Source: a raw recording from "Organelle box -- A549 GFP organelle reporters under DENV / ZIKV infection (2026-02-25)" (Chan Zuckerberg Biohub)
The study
Live A549 human lung adenocarcinoma cells, each well carrying one GFP-tagged organelle marker, are imaged in 3D every 6 h on a spinning-disk confocal in two uninfected wells, a Dengue-infected well and a Zika-infected well.

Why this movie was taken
It is one of 9 fields from the Dengue well (C1) with this marker, part of a collection made to film organelle markers with and without virus; it was not selected for what it shows. Left panel: GFP-tagged EDC4, a P-body marker, as a maximum projection that may not span the whole cell depth, shown at gamma 0.7 with fixed contrast; the brightest parts can saturate. Right panel: label-free phase of the same field, one plane. Scale 0.352 µm per pixel. Only 4 frames, at 0, 6, 12 and 18 h after the first frame; filming began a few hours after virus was added, dose not given. No channel reports which cells are infected. Cells can move, divide or detach unseen between frames. Bleaching, drift and focus are not corrected. Fields of one well may overlap and are not independent replicates.

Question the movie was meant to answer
In a well given Dengue virus, do the EDC4-GFP signal and the cells' number, shape or position change over 18 h, and if so how?

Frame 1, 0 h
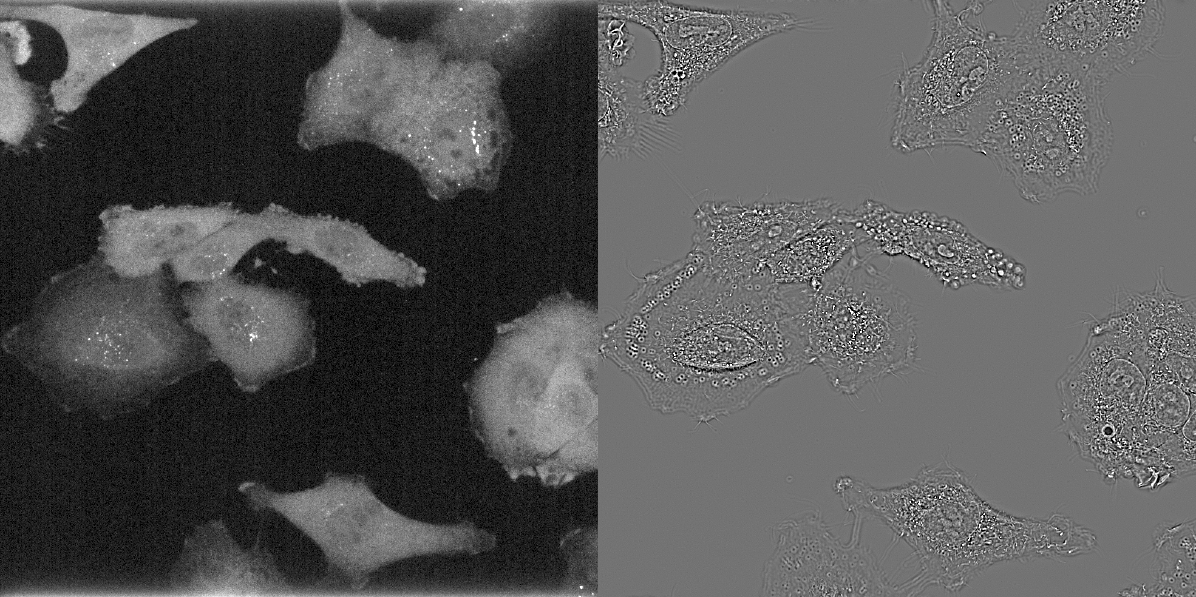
These A549 lung carcinoma cells carry GFP on EDC4, the scaffold that helps bring the decapping enzyme DCP2 together with its cofactors. EDC4 exchanges between a soluble cytoplasmic pool and P-bodies, membraneless condensates that gather decapping factors and translationally repressed mRNA. Dengue probes this system because its positive-strand RNA genome is translated and copied in the cytoplasm, on ER membranes. In other work, flaviviruses disrupt P-bodies, West Nile virus recruits P-body proteins such as DDX6 to its replication sites [PMC3939463], and structured Dengue RNA stalls the decay nuclease XRN1 [PMC3968743].

Here most EDC4 is diffuse, and condensation differs greatly between cells. The right-hand cell of the upper group, the large, flat, dim cell and its smaller neighbour hold many puncta around the nucleus, while the spindle-shaped cell has almost none and the elongated cells have few beyond one small perinuclear cluster. The dim cell has less EDC4 than the spindle-shaped cell but far more puncta, so total EDC4 does not simply set P-body number. The small puncta are probably P-bodies; the brightest irregular clumps could be merged or crowded P-bodies, aggregates or autofluorescent lysosomes.

Phase shows attached, mostly well-spread cells with many cytoplasmic granules and open space for movement. None is clearly dying. Infection is only hours old and unmarked, so this variability cannot be assigned to Dengue; it is the starting point for comparison.

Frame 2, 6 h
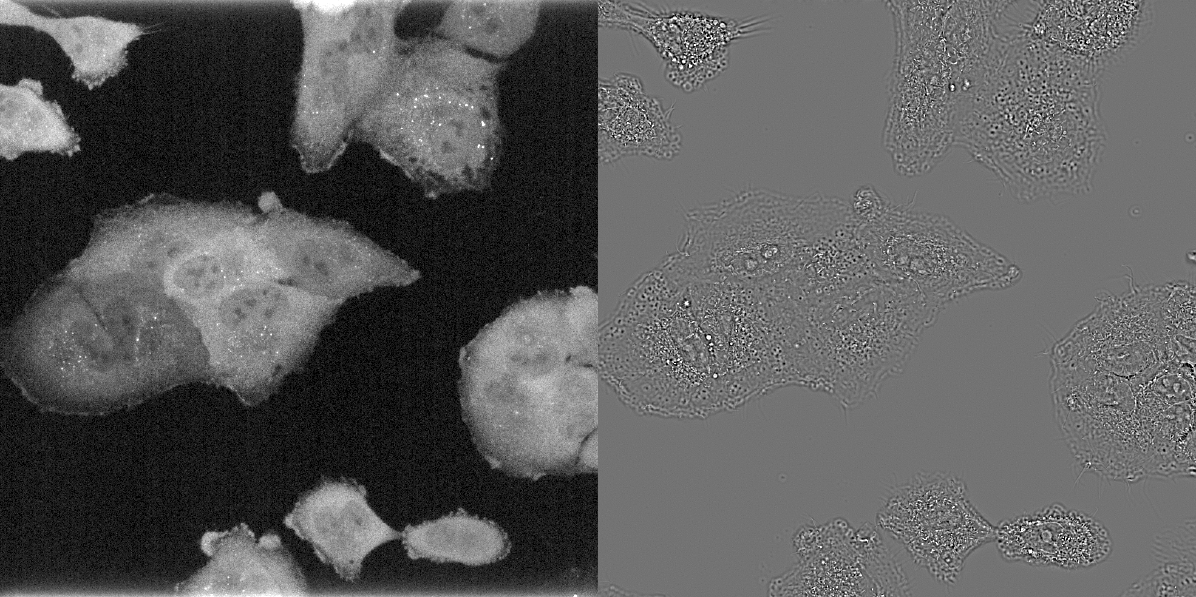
The cells are still spreading, moving and probably dividing, and the followed cells have kept their P-bodies. The spindle-shaped cell has been replaced by two smaller cells joined by a thin strand, most likely daughters with a remaining intercellular bridge. The large dim cell's place now holds two similarly dim territories, each with a nucleus and partly separated by a narrow seam. It may have divided too, though failed cytokinesis would also leave two nuclei. In other work P-bodies disassemble in mitosis and re-form from late cytokinesis onward [PMC3534667]; puncta beside both nuclei fit that, although mitosis itself fell between frames.

The neighbouring cells have flattened and closed their gaps into a continuous island, probably by extending lamellipodia and making contacts. Cells in uninfected wells of this experiment also spread and join over the same hours, so this need not be a response to virus.

The bright clumps in the small neighbour and in the upper-right cell have given way to scattered puncta. This favours mobile, crowded P-bodies over fixed aggregates, though moving lysosomes remain possible. Continued proliferation without evident death shows no overt Dengue damage yet, but does not show that these cells are uninfected.

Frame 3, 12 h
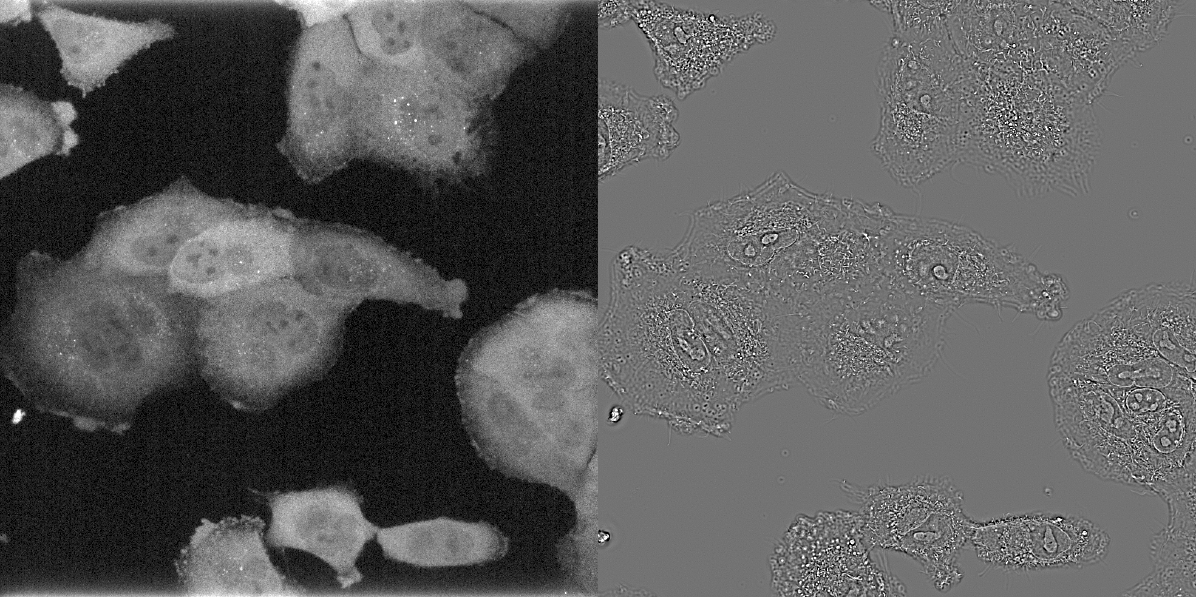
The cells remain motile and attached while visible P-bodies become scarcer. Bright EDC4 puncta across the field fall from about 39 to 19: the large dim cell keeps only a few fainter ones, its small neighbour is now nearly diffuse, and the upper-right cell keeps a perinuclear cluster but a thinner one. Condensates dissolving or shrinking would explain this, though a focus shift could also hide them. Puncta density also falls in uninfected fields of this experiment over these hours, so the decline is not evidence of Dengue; growth, crowding, medium ageing or bleaching could contribute. The tapered cell goes the other way, with a faint cluster beside its nucleus.

The tapered cell has pushed its blunt leading end almost 20 µm into open space, probably by actin-driven protrusion, with rounded blebs at the tip. The presumed daughters stay connected at a narrow junction, either from delayed abscission or a retained cell contact. Their EDC4 is still mostly diffuse at least 6 h on, so recent mitosis alone poorly explains their few P-bodies; the presumed mother had few as well, which points instead to a stable cell state.

The dim cell's two nuclei lie side by side with no clear boundary now, which leaves a binucleate cell as likely as two apposed daughters.

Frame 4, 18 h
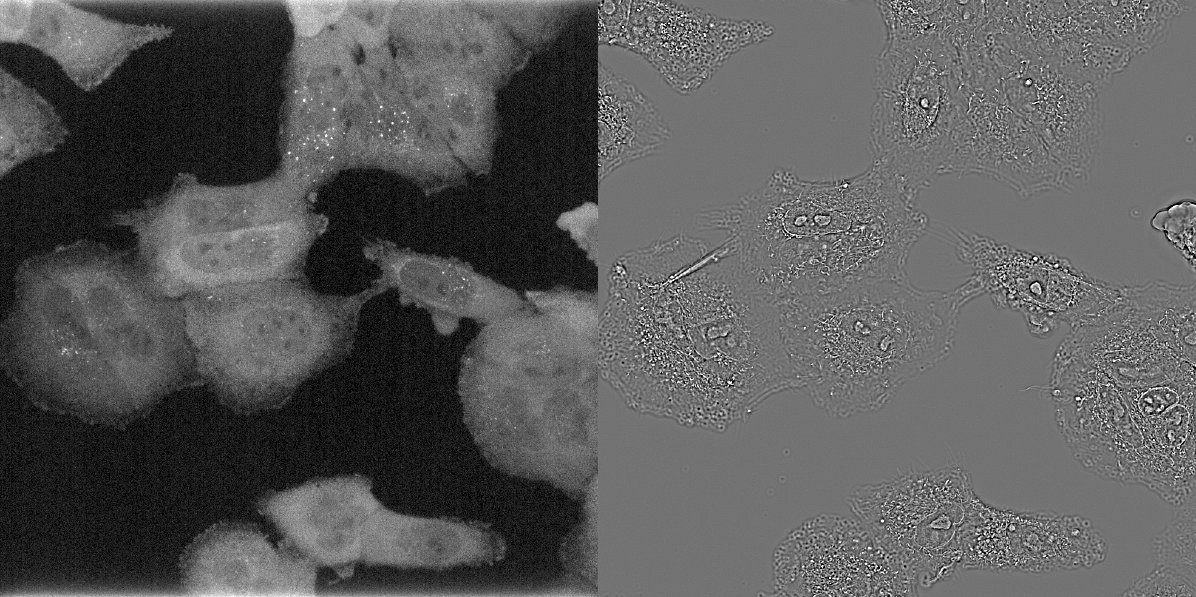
EDC4 condensation rebounds, but mainly in one group of cells. Bright puncta rise from about 19 to 45 across the field, and some 35 of these lie in the upper group. Its left-hand cell had only a few weak foci and now holds many bright, separate puncta beside and below its nucleus, more than at any earlier time. A second field of puncta persists beside it, and a weaker perinuclear cluster lies beyond a seam to the right; whether these two belong to one cell is unclear. The tapered cell's puncta are sharper too, while the dim cell keeps one small cluster and its neighbour stays diffuse. More repressed mRNA leaving translation could drive this, through stress, cell state or infection; focus could contribute, but not to one group alone. Three uninfected fields show no such rebound, but neither does another Dengue field, so it cannot be credited to virus.

The tapered cell has pulled out of its island, its nucleus moving about 35 µm, reached the large neighbouring island and left a thin tether behind, consistent with migration and incomplete rear release. Its side protrusion may be a bleb. The upper cells of the old island have meanwhile bridged the gap to the upper group, joining the two. The presumed daughters now share a broad contact, so their junction is not simply a persisting thin bridge. In the dim territory a diagonal step in EDC4 level runs between the nuclei, which favours two apposed cells.

The followed cells remain attached, but a compact, refractile, blebbing cell has appeared at the field's edge. It may be dying, dividing or newly arrived; its origin was not seen.

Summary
EDC4 exchanges between diffuse cytoplasm and P-bodies, condensates of decapping factors and repressed mRNA; their abundance can shift as translation and mRNA decay change. At 0 h, most EDC4 was diffuse, while P-body-like puncta were conspicuous in only some cells, including the upper-right cell, the large dim cell and its small neighbour. By 6 h, cells had spread into a continuous island, two probable daughters had replaced the spindle-shaped cell, and the dim cell's place held two nuclei. At 12 h, bright puncta had halved across the field, fading in the dim cell and its neighbour while the upper-right cell kept a thinner cluster. At 18 h they had recovered, mostly in the upper group, where the left-hand cell gained many. The tapered cell had left its island to meet another, and the rest of that island had joined the upper group. The probable daughters stayed mostly diffuse. Most cells stayed attached, but a compact, refractile, blebbing cell at the edge at 18 h could be dying or dividing, so death cannot be excluded.

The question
Partly. EDC4 changed cell by cell: bright puncta went from about 50 to 39, 19 and 45 at 0, 6, 12 and 18 h, falling in the dim cell between 6 and 12 h and rising in the left upper cell between 12 and 18 h. Three uninfected fields also lost puncta per cell area, so the fall is not specific to Dengue. They lacked the late rise, but so did another Dengue field; in a further Dengue field a late rise came largely from one rounded cell. Number rose by at least one if the paired cells at 6 h are daughters; cells entering or leaving the field prevent a firm total. Shape and position clearly changed through spreading at 6 h, protrusion at 12 h and migration and joining by 18 h; cells in uninfected fields spread and joined too. None of this can be assigned to Dengue, because infected cells are unmarked. Bleaching, focus and projection depth also limit puncta comparisons.

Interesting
1. The upper group is rich in puncta at 18 h, while others remain diffuse. This could reflect local stress, shared lineage or infection. The increase is fairly certain, its cause unknown. Staining for DCP1A, DDX6 and Dengue NS3 or double-stranded RNA would identify the puncta and infected cells; cycloheximide, which traps mRNA on ribosomes, should dissolve true P-bodies.

2. The dim cell showed one large nuclear outline at 0 h and at least two nuclei side by side afterwards. A partial seam at 6 h and a step in EDC4 level at 18 h favour two tightly apposed cells, probably daughters, but no border was clear at 12 h, so failed cytokinesis or fusion remains possible. Confidence is moderate to low. Minute-scale imaging with membrane and histone markers would decide.

3. The probable daughters had a narrow link at 6 and 12 h but broad contact at 18 h. They may have re-adhered after abscission, or kept cytoplasmic continuity. Confidence in the shape change is high, in continuity low. Staining midbody proteins and photobleaching GFP in one cell, then watching for loss in the other, would test this.

